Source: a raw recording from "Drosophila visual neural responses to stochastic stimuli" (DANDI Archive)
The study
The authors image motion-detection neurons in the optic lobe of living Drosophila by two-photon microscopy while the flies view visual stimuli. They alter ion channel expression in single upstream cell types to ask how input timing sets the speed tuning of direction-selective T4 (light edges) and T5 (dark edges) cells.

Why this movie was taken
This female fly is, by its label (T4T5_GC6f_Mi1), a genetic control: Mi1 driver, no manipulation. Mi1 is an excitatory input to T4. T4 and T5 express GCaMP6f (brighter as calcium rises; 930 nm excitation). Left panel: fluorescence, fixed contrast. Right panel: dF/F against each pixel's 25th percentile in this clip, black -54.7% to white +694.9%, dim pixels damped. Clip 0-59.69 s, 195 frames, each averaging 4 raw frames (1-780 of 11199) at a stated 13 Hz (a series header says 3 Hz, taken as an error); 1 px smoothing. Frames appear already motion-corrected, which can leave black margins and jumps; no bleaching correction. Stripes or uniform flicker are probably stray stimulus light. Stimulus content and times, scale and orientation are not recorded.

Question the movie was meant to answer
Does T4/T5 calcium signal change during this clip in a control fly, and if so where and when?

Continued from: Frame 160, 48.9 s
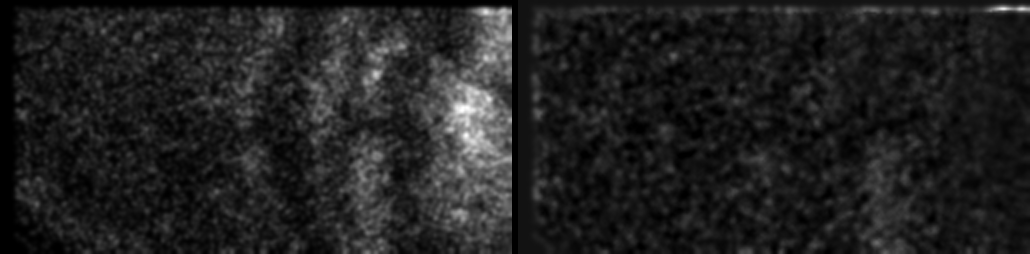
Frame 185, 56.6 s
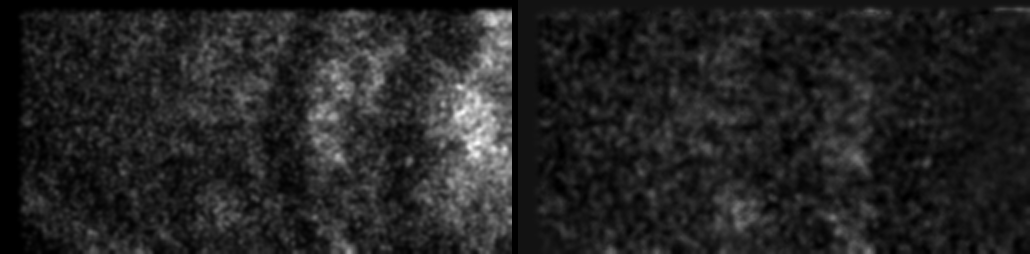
The T4/T5 population returns to resting calcium after the fourth volley, then begins a fifth. The late activity in the band beside the brightest mass fades by about 50 s, and the bands rest through 55.4 s, so again no lasting elevation remains.

At 56.0 s a patch lights up at or just beyond the more distant band, well away from the border strip, and by 56.3 s compact spots appear in the parallel band. By 56.6 s the parallel band is raised along a stretch, with the distant patch persisting, a spot near the field edge opposite the strip and a diffuse haze between. Separate patches suit several groups of cells receiving input together. The response is weaker than the earlier volleys and the band beside the brightest mass hardly joins in; tissue shifted slightly, but that cannot easily make isolated spots.

The patch occupies the same place as the one at 7.7 s, about 48 s earlier. The stray-light offset had fallen to its low level by about 50 s and rises again from about 55.5 s, 24 s after the third volley's rise began. A 24 s light cycle in which the edge's direction alternates would fit both intervals.

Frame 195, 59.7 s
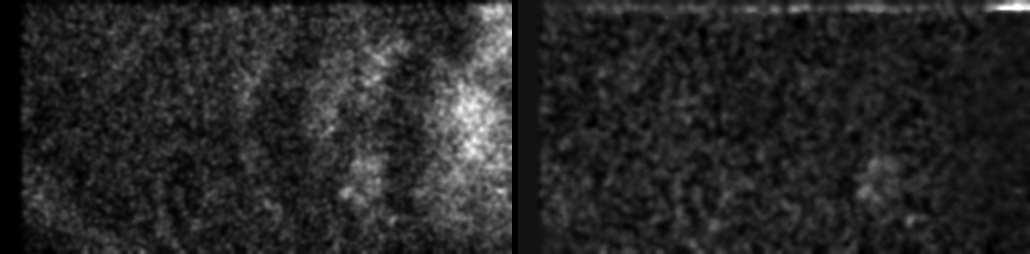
The weak fifth T4/T5 volley travels toward the border strip as it fades. The parallel band's rise began well away from the strip at 56.3 s, lay nearer mid-band around 57 s and is strongest closer to the strip by 57.5 s, when a small spot near the more distant band is also raised on that side. This order weakens my focus-shift explanation and is opposite to the third and fourth volleys but like the first and second. The parallel band leads here as well as in the third and fourth, so the choice of band does not follow travel direction strictly. By 58.2 s the population is near rest.

At 59.4 s a compact spot appears in the band beside the brightest mass, and by 59.7 s a wider group of neurites there is raised in fluorescence and dF/F, while the mass stays low. It lies close to where the first volley began at 11.1 s, about 48 s earlier, and follows the weak rise in the distant patch by a similar 3-4 s. It is therefore probably the start of a repeat of the first volley, but the clip ends before its spread can be seen.

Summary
T4 and T5 compare differently delayed inputs from neighbouring points in space, so motion should drive small retinotopic groups of cells. GCaMP6f reports the resulting calcium. After a weak rise at 0.3-2.2 s and a patch at 7.7-8.0 s, clear volleys ran through the arbor bands at 11.1-12.9 s, 23.4-26 s, 31.7-36.6 s and 45-49.5 s, with a weaker one at 56-57.8 s. Calcium moved along the bands as earlier-active neurites cleared: toward the border strip in the first, second and fifth volleys, and away from it in the third and fourth. The third crossed the visible length of one band in about 3.5 s and peaked locally at 34.5 s, at the site where the first began. The fourth also lit fine processes. Calcium returned to rest between volleys, and a new group brightened at 59.4-59.7 s. The brightest mass kept low dF/F. A uniform stray-light offset rose from about 7.7, 31.4 and 55.5 s and fell from about 21 and 47 s, so the screen probably ran a 24 s light cycle. Other control flies show a similar offset and respond at similar times, so the main volleys are almost certainly visual.

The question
Yes, T4/T5 calcium changes in this control fly. The strongest evidence is at 11.1-12.3, 23.7-24.9, 32.3-34.8 and 45.2-46.5 s, when compact neurites rise in both fluorescence and dF/F and then fade. Responses lie in the band beside the brightest mass, the parallel band, a more distant band and, at 32.3 and 45.5 s, oblique fibres. The 56 s volley is weak, 59.7 s is cut off by the clip's end, and patches at the margin are unreliable. The third volley and the approach to the first fall while the offset rises; the second and the later part of the fourth fall while it drops. Light edges driving T4 and dark edges driving T5 would fit. In other work, T4/T5 recordings begin with such edges moving in four directions (PMC13211874), but this clip's stimulus is not recorded. The movie therefore cannot assign responses to T4 or T5, a direction or a named layer. It cannot test speed tuning or Mi1's role.

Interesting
1. Sweeps reverse and the leading band changes: the band beside the brightest mass dominates at 11.7-12.6 and 24.0-24.9 s, the parallel band at 32.3-33.2 and 45.2-46.5 s. They may be lobula plate layers with opposite preferred directions. Confidence is moderate, because both bands respond in several volleys and the fifth travels toward the strip yet favours the parallel band. Present edges in four directions with logged times, and identify layers anatomically.

2. One site begins the first volley at 11.1 s, responds late in the reversed third at 34.5 s, and a group close to it lights at 59.4 s. Overlapping terminals of oppositely tuned cells, or incomplete direction selectivity, could explain this. I am confident of the first two responses, unsure of the cause. Label single cells sparsely and present both directions.

3. Calcium rises in fine processes alongside terminal-like clumps (45.5-46.5 s). Axons may carry depolarisation that opens calcium channels along their length. I am fairly sure of the signal, but unsure the compartments share a cell. Label single cells sparsely, and compare voltage with calcium in axon and terminal.

